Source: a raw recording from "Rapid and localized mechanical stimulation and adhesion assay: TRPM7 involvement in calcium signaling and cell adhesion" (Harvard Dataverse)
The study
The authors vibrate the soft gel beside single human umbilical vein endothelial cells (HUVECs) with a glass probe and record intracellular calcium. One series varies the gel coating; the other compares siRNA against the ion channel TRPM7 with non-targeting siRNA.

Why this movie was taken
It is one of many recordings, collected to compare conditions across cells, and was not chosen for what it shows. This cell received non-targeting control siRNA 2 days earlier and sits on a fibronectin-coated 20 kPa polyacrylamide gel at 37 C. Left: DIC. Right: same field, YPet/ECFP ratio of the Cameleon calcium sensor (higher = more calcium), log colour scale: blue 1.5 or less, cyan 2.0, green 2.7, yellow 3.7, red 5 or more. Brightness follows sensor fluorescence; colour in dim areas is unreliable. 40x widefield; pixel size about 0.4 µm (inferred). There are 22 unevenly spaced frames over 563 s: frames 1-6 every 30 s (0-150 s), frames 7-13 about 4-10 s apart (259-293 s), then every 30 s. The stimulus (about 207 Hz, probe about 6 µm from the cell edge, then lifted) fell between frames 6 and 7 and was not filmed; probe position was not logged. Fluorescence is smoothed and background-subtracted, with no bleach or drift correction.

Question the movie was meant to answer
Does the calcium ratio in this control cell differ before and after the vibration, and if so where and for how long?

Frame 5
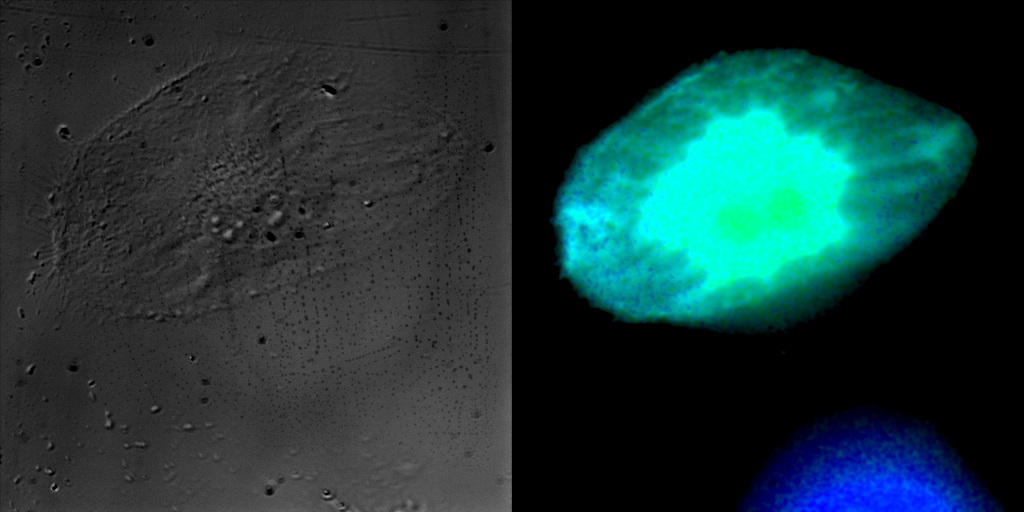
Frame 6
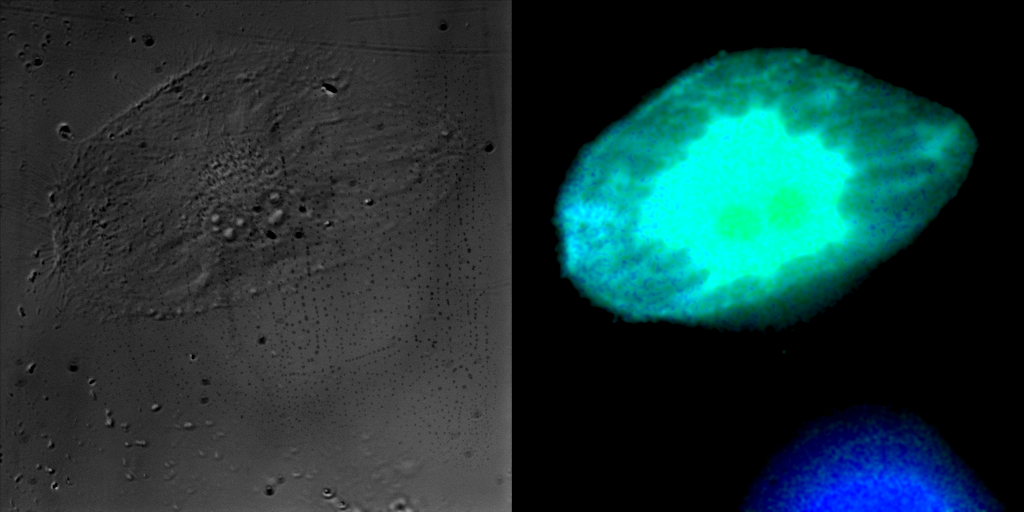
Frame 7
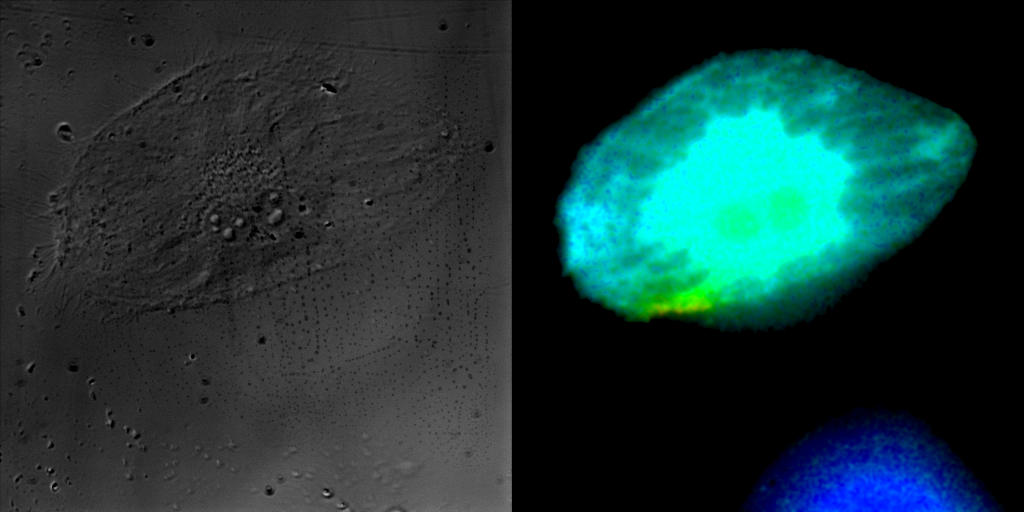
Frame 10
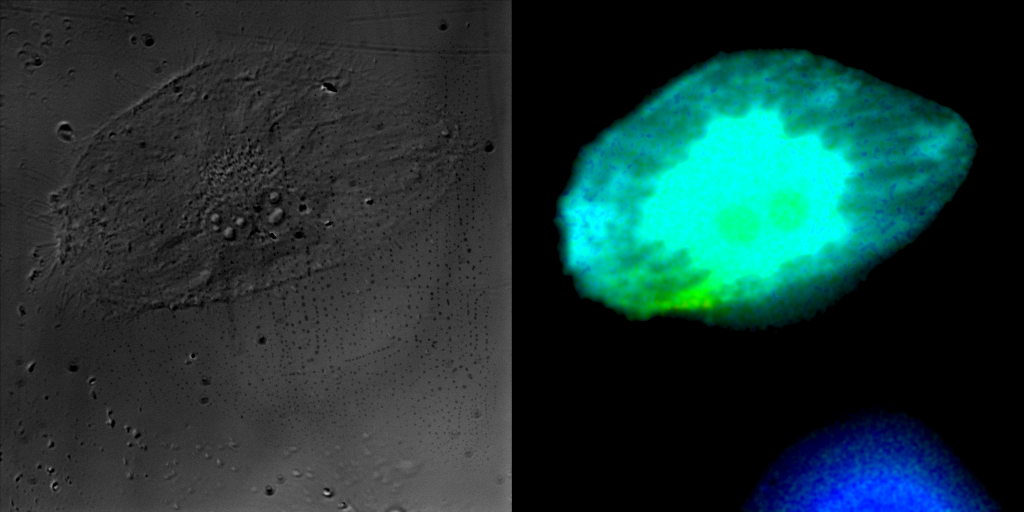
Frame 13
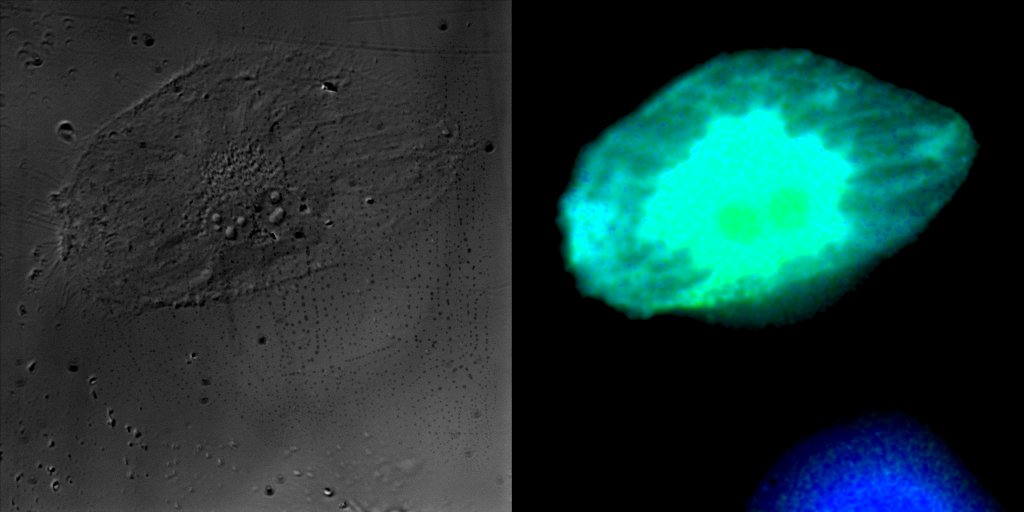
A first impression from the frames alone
Calcium source at one margin stays active after the probe has been lifted, then shuts within seconds. Seen: frame 7 (about 259 s true time) shows no probe in DIC, yet the margin strip holds a mean Cameleon ratio near 3 through frame 9 (about 268 s), and the raised zone widens along the edge and inward. It falls from frame 10. Known: buffered calcium spreads several micrometres within seconds, so a strip that stays high while its surroundings fill needs continued supply. Inference: the source outlasts the strain by at least about 9 s. A channel gated only by ongoing strain should close when the load is removed. Alternatives are slowly inactivating or signalling-coupled entry, residual tension in the cortex, local IP3-driven release, or a small membrane tear that reseals over seconds to tens of seconds. The background and notes treat this as channel entry or ER release. A resealing wound also predicts local entry, abrupt closure and local cortical contraction, and was not considered.

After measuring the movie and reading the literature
One cell edge's calcium stays raised after stimulus
In one human endothelial cell, a short stretch of edge stayed high in calcium and the raised zone grew for up to 9 seconds after filming resumed following a brief vibration of the gel, which hints that calcium was still being supplied; none of five other movies showed the same local pattern.

The tests that would settle this claim could not be run: no impermeant dye, no calcium-free or blocked control of this cell, and no logged lift-off. The one test that could be run, a diffusion model, only weakly favours it. No other movie of five opened (seven stimuli) shows the same local pattern.

What is seen, in one cell: when filming resumes, a strip of the lower-left margin has risen from a ratio of about 2.0 to 3.0 and holds for three frames (2.98, 3.05, 3.01), then declines to 2.05 by 323 s while distant cytoplasm stays flat. Summed local excess grows by 46% from frame 7 to frame 9 and calcium spreads inward. Against a source still fully on at frame 9, the hottest areas shrink and the outermost band falls between frames 8 and 9. The decay is gradual, so "shuts within seconds" is too strong.

Was supply continuing? With a fast linear sensor, a finished pulse can spread but cannot gain calcium. A sustained source closing about 8-10 s after frame 7 fits best (chi2/N 5.19), a finished pulse without lag is worse (6.42), and a finished pulse read by a slow, saturating sensor is close (5.58), missing mainly frame 9. None fits well. I put continued supply at 55%.

Was the strain over? The paper characterises the vibration to 180 ms, calls its decay very quick, and says imaging resumed after lift. Remaining debris shows no displacement beyond drift and no probe shadow is confined to the plateau. Tension inside the cell is not excluded.

Cause is untested. The edge stepped inward about 2 µm on the hot segment between frames 6 and 7; contraction, detachment and wounding all predict that, so it does not single out a tear. Elsewhere in the set, one cell shows a global wave growing for 20 s, one TRPM7-siRNA response is weak and roughly flat, one is clipped, two responses fall at once and one cell hardly responds. One TRPM7-siRNA cell has a later margin event, rising over about 20 s and gone within 12 s, with no further stimulus logged; it may be spontaneous or delayed, and shows only that such a local event can occur without ongoing load.

The nearest paper opened, PMC3203865, reports local HUVEC responses to gel vibration; responses need external calcium, and mainly local ones remain after ER depletion or PLC block. Ordinary entry is therefore the leading reading. What is left as new is a weakly constrained source duration and an accompanying edge step, in one cell.

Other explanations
1. Brief pulse ending 1-3 s before frame 7, read by a slow, slightly saturating sensor: about 35%. It predicts the growing sum (119, 195, 205 against observed 152, 200, 223) but 0.82 in the hot strip at frame 9 where 0.97 is seen. Sensor kinetics were not measured; D2-C4 falls from 3.55 to 3.03 in 5 s, compatible with a lag of a few seconds.
2. Continuing supply through channels (stretch-activated or signalling-coupled): about 35%. For: published drug results in similar cells. Against: nothing specific; untested here.
3. Continuing supply through a small resealing tear: about 10%. For: local rise and inward edge step on the same segment. Against: modest peak, no bleb or debris seen, no abrupt loss of sensor brightness (169 to 185 at frame 7, then gradual fall, partly from the moving edge). No dye. The edge step fits contraction, mechanical detachment or wounding equally.
4. Continuing supply by local IP3/ER release: about 10%. Disfavoured by the published drug results only.
5. Unprompted margin event coinciding with the stimulus: about 5%. One such event is in D2-C4 (2.73, 3.05, 3.72, 4.51 over 423-444 s; 2.98 at 456 s), though it could itself be a delayed response.
6. Other, including residual tension inside the cell or artefact: about 5%. Gel still loaded is not supported.
Rivals 2-4 are the 55% of continuing supply.

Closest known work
Nearest, opened: PMC3203865, same lab. HUVEC, vibrated gel, Cameleon; 80% global and 20% local responses with time courses, and EGTA, Gd3+, streptomycin, thapsigargin, U73122, ML-7 and CytoD tests. Same: local response to a brief nearby vibration. Differs: deeper probe, about 140 Hz, no source-duration analysis in the passages read. Left as new: only an estimate, in one cell, of how long the local source may last after filming resumes, and the edge step on the same segment.
PMC4422584 (opened): source paper; same preparation, local transient after a stimulus that has decayed; no duration analysis.
PMC4337650 (opened by keyword): laser-tweezer force in human mesenchymal stem cells; membrane influx with ER release blocked starts on average about 20 s after force and is reduced by TRPM7 siRNA. Differs: other cell, sustained traction.
PMC6685976 (opened by keyword): traction-evoked local Piezo1 flickers without external force. Differs: not post-stimulus.
PMC9527316 (opened by keyword): laser wounding of endothelial cells; dye uptake restricted within the first seconds, calcium-dependent. Differs: deliberate rupture.
PMC5960674 (not opened; abstract): brief optical-trap force evokes calcium transients in neuroblastoma cells.

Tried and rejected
Display clipping, drift, bleaching and a lingering probe shadow: rejected as main causes. Brief pulse without lag: rejected by fit; with lag: not rejected. Rim displacement from DIC patch correlation: discarded, correlation about 0.4. Strip values after about 353 s: discarded, because the retreating edge leaves background pixels in the fixed strip.
Processing limits: smoothing (sigma 1.5 px), per-frame background subtraction, hue decoding and 4-10 s sampling could alter amplitude and timing, and the ECFP and YPet images are taken one after the other. They are unlikely to create a 46% local rise while the distant area is stable, but could affect the small frame 8 to 9 change. The strip was chosen from the raised frames, which biases its level upward; the unthresholded window sum does not rely on that choice.
Fits used limited restarts; pixel size is inferred, so diffusion constants are not trusted. A planned scan for unprompted local events in all movies did not run (call limit), so the D2-C4 event is a single by-eye find measured in a check with pixels chosen at its peak. Literature searches were few and mostly off-target.

